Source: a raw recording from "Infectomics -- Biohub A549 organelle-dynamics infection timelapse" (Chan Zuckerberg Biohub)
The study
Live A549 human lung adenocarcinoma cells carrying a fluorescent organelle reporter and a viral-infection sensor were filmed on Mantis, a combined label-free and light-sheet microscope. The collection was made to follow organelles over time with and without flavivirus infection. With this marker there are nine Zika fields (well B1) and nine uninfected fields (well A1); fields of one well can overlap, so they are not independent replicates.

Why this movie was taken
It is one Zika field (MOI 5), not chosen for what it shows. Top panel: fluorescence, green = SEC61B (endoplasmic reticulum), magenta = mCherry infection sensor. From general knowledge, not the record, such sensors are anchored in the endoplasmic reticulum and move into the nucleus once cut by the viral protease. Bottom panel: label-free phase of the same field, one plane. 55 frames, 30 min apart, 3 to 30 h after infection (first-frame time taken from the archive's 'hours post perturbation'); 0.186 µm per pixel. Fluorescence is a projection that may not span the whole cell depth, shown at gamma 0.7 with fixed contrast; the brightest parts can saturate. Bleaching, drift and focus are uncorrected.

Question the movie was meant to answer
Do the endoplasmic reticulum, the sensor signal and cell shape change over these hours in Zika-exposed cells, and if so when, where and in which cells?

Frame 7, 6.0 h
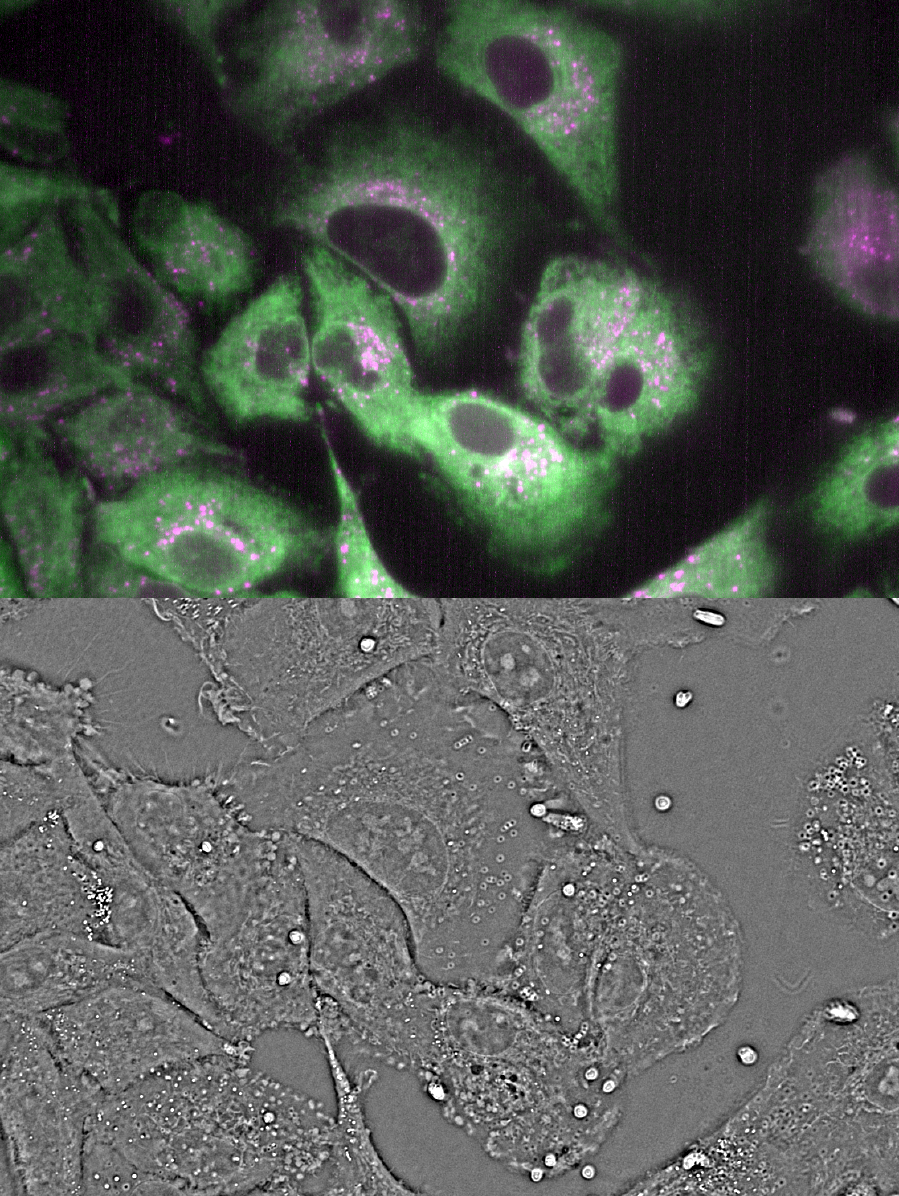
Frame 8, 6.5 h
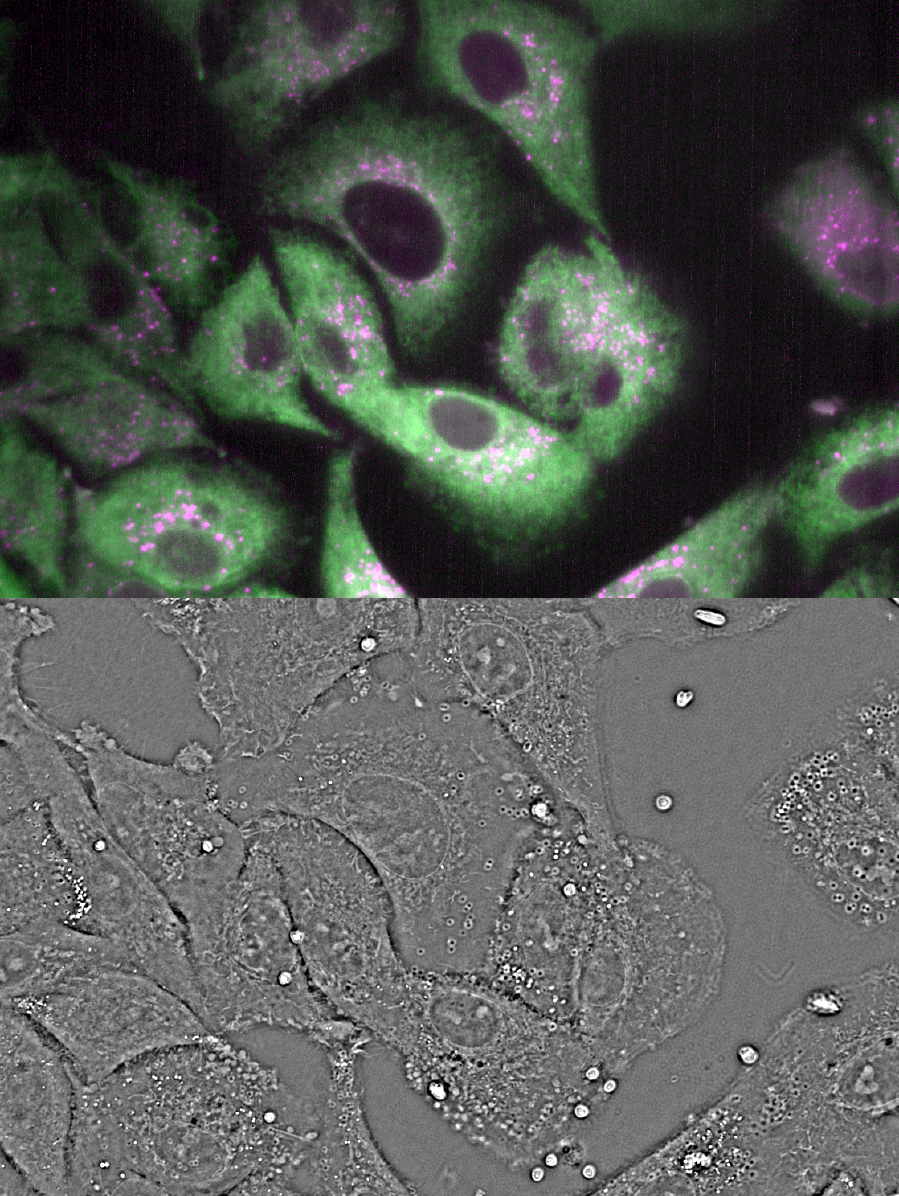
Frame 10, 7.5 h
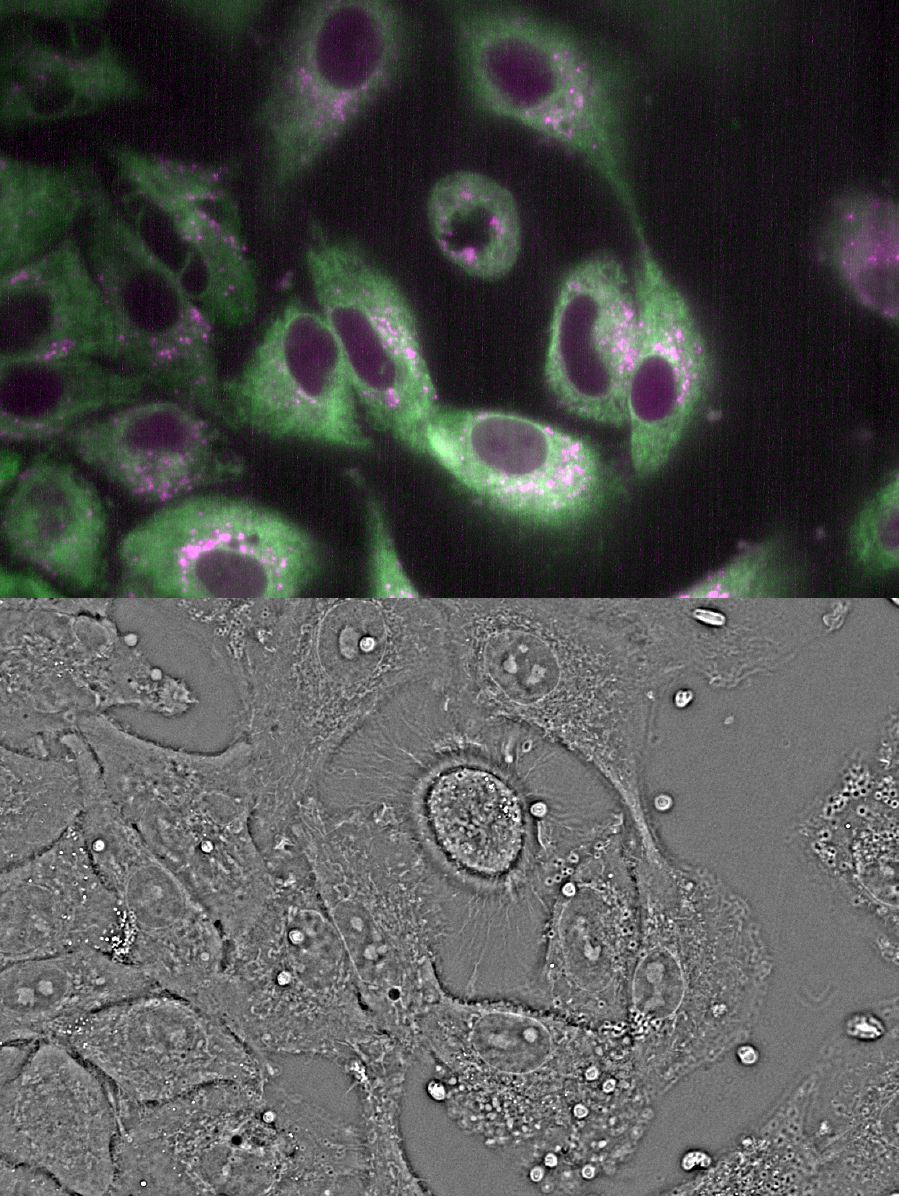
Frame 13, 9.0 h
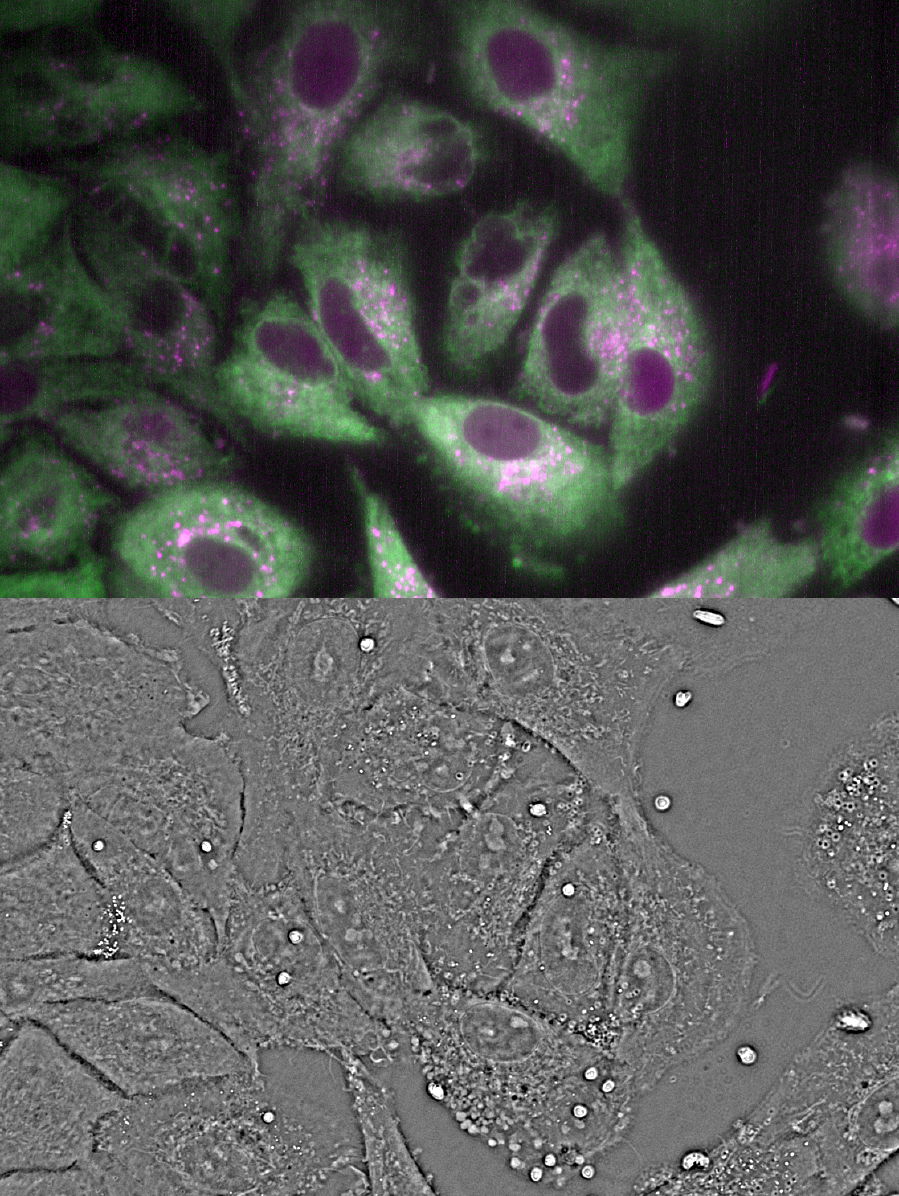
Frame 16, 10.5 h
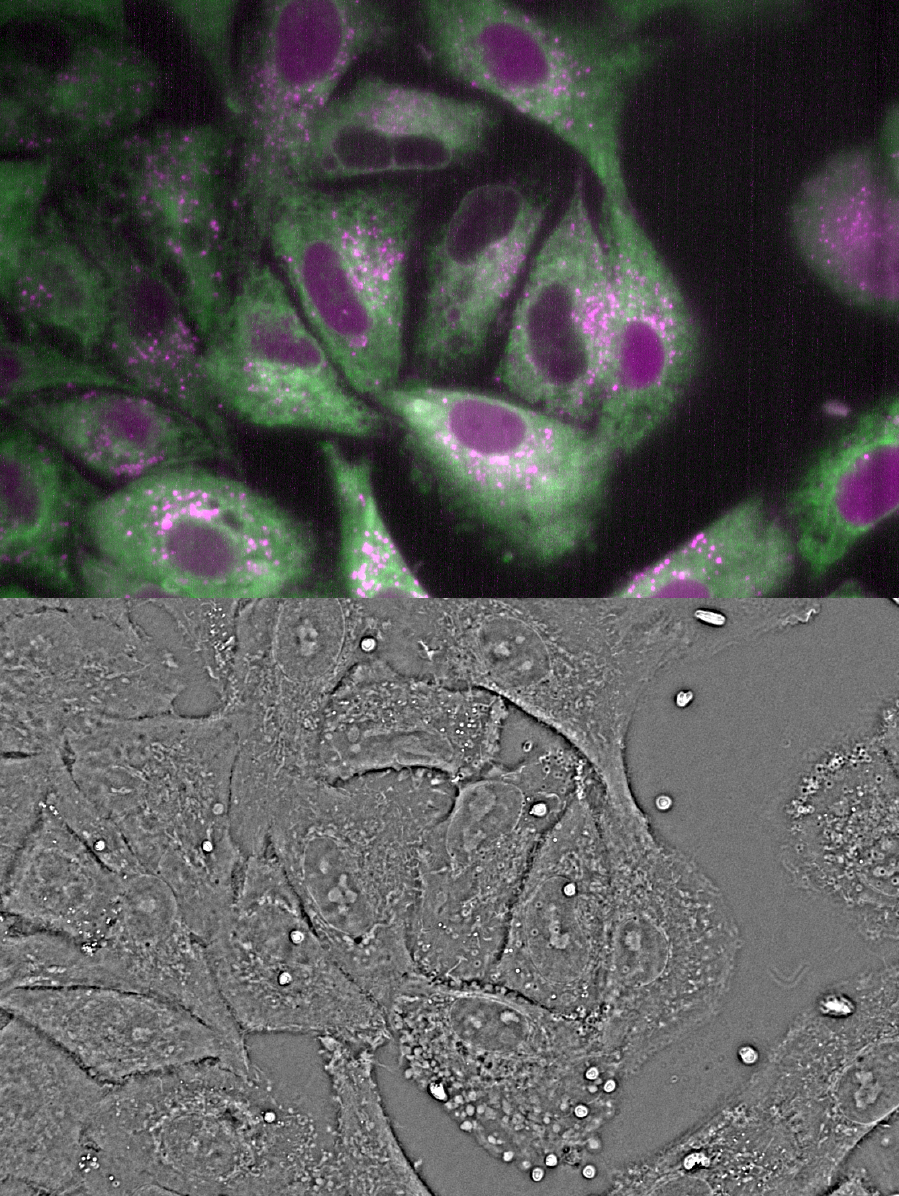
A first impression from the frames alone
Unequal inheritance of sensor puncta at division lasts about 24 h, and the puncta-rich sister vacuolates first. Seen: at 6.0 h one newborn holds a dense juxtanuclear cluster of sensor puncta and its sister holds few. The difference is still visible at 10.5, 15, 22 and 30 h. The puncta-poor sister keeps a denser one-sided SEC61B area, while the puncta-rich sister has thinner ER. Nuclear mCherry rises almost in parallel in the two, yet the puncta-rich sister vacuolates from about 22.0 h and the other only from about 25.5-26 h. Established: mCherry resists acid and can accumulate in lysosomes. Inference: an uneven endolysosomal share set at cytokinesis could bias when vacuoles form, independently of how far sensor cleavage has gone. This is one pair, so chance is a strong alternative.

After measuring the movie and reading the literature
Daughter with brighter sensor dots vacuolates first
In the two pairs of daughter cells that could be scored in Zika-exposed wells, the daughter with the brighter sensor dots formed clear vacuoles one to three hours before its sister, but two pairs could agree by chance and the infection sensor was not equal between sisters, so the dots cannot be called the cause.

Two sister pairs could be scored for both birth and vacuole onset, and in 2 of 2 the daughter with the stronger punctate sensor signal vacuolated first. That agreement arises by chance half the time, and the tests that could raise it above an anecdote (all divisions, a lysosome marker, a viral marker, neighbour-pair controls) could not be run.

In the main movie the mother's puncta are already one-sided when it is round at 5 h, and one newborn has 2.6-3.7 times its sister's punctate signal at 5.5-6.5 h. With nuclei excluded it stays ahead in 44 of 44 frames from 8.5 to 30 h, but the ratio drops from 2.4-3.4 before 18 h to 1.4-1.7 after, and spot numbers are nearly equal. Without that exclusion the late ratio is about 1.0. So an early uneven split is secure; its persistence to 30 h is weaker than first written. The image is a projection that may miss cell depth, and frames 31-33 are blurred, but a constant sign over a day makes focus an unlikely sole cause.

Large clear vacuoles appear at 22.0 h in the puncta-rich daughter and at 24.5-25 h in its sister, scored by eye. The denser one-sided SEC61B area of the puncta-poor sister is present from about 19 h, but the second pair shows no such link.

The claim that vacuole timing is independent of sensor cleavage is not supported. The puncta-rich nucleus has up to 23% higher mCherry and reaches middle levels one to two hours sooner, until the sister overtakes after 24 h. Evidence against this lead must be stated too: one measure gives equality at 11 h, and area times intensity shows no lead.

In the second pair, in field B_1_000001, the early puncta ratio is 1.1-1.9, the nuclear ratio grows from 1.1 to 1.38 before vacuoles, and onset is 24.5-25 against 26-26.5 h. The larger nuclear lead goes with the shorter lag, which speaks against sensor progress simply setting the timing.

Puncta alone are not sufficient: uninfected cells in the one field viewed are full of them by 29 h without such vacuoles. My reading is an ordinary uneven split of clustered vesicles in sisters that also differ a little in sensor signal, with chance order close behind. Cause, puncta identity and viral load are untested. The nearest paper opened, PMC8836802, shows unequal lysosome inheritance with later sister differences in neural stem cells; only the pairing with vacuole order in infected cells is left as new.

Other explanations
1. Chance order in two pairs, unrelated to puncta or sensor (about 35%). Two pairs agree by chance half the time; lags of 1-3 h are short against the spread among cells in these fields, some vacuolating at 22-30 h and others not at all. Against: nothing decisive.
2. The reader's reading: inherited endolysosomal load sets vacuole time independently of cleavage (about 10%). For: direction 2 of 2; the larger early ratio (2.6-3.7x v 1.1-1.9x) goes with the longer lag (2.5-3 h v 1-2 h), and the main pair's total nuclear signal is about equal. Against: nuclear concentration differs in the same direction in 2 of 2; uninfected puncta-laden cells do not vacuolate; at least three puncta-rich Zika cells (two late-born lower-left daughters and the bright lower-centre cell of the main movie) have no large vacuoles by 30 h (by eye). The two daughters are only 11 h old by then, so they are weak counterexamples.
3. Focus or projection depth produces the puncta difference (about 5%). For: the image is one projection that may miss part of the cell, and focus slips at frames 31-33. Against: sign constant in 44/44 frames with nuclei excluded, and the mother's cluster is one-sided.
4. Unequal sensor amount in the sisters would raise nuclear and punctate mCherry together; not excluded, and contained within the best explanation.

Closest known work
Nearest opened: PMC8836802 (passages). Human neural stem cells; LAMP1 lysosomes split asymmetrically (at least 50% more in one daughter) in about 27-40% of divisions, and LysoTracker share goes with later HES1 reporter differences. Same: unequal vesicle inheritance, then a difference between sisters. Differs: stem cells, marked lysosomes, no virus, no vacuoles. What is left as new here is only the pairing with vacuole order in infected cells, in two pairs.
PMC9640912 (opened, passages): ER/protease reporter in dengue-infected U2OS cells; nuclear reporter rises per cell over 20-24 h. Same: sensor principle. Differs: no daughter pairs, puncta or vacuoles in the passages returned.
PMC9555206 (not opened; abstract opening): Zika-induced vacuoles in human neural progenitors, called a signature of paraptosis. Same: Zika vacuoles. Differs: no single-cell order in the part seen.
PMC12322191 (not opened; abstract opening): in C. elegans, mitochondrial density in the daughter fated to die correlates with time to death. Same: organelle share and timing. Differs: organism, organelle, no infection.
PMC5850402 (not opened): fluorescent cell-based system for live imaging of Zika infection.

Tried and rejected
First spot measure included nuclear edge and neighbour signal and its nuclear outlines were poor before frame 31; it gave upper/lower ratios below 1 at frames 31 and 46. The background-subtracted measure still gave late ratios near 1.0; the ring excluding nuclei is preferred but was chosen after seeing these. In B_1_000001 the ring ratio is not above 1 in 2/8 frames at 7.5-11 h and 2/6 at 22-24.5 h (42/46 overall). The late main-movie division (18.5-19 h) gives daughters without clear vacuoles by 30 h, so no order. The upper cell dividing at 7.5-8 h ends as one multi-lobed cell and dies at about 16.5 h (supplied stills). The right-edge cell, with many puncta, vacuolates at about 24 h; its birth was not seen. In B_1_001000 a cell that I take, without frame-by-frame tracking, for the puncta-rich daughter vacuolates by about 22.5 h; its sister was lost. Not done: field-wide correlation of puncta with vacuole onset; partition in uninfected divisions; search on random lysosome partition (refused, calls exhausted).

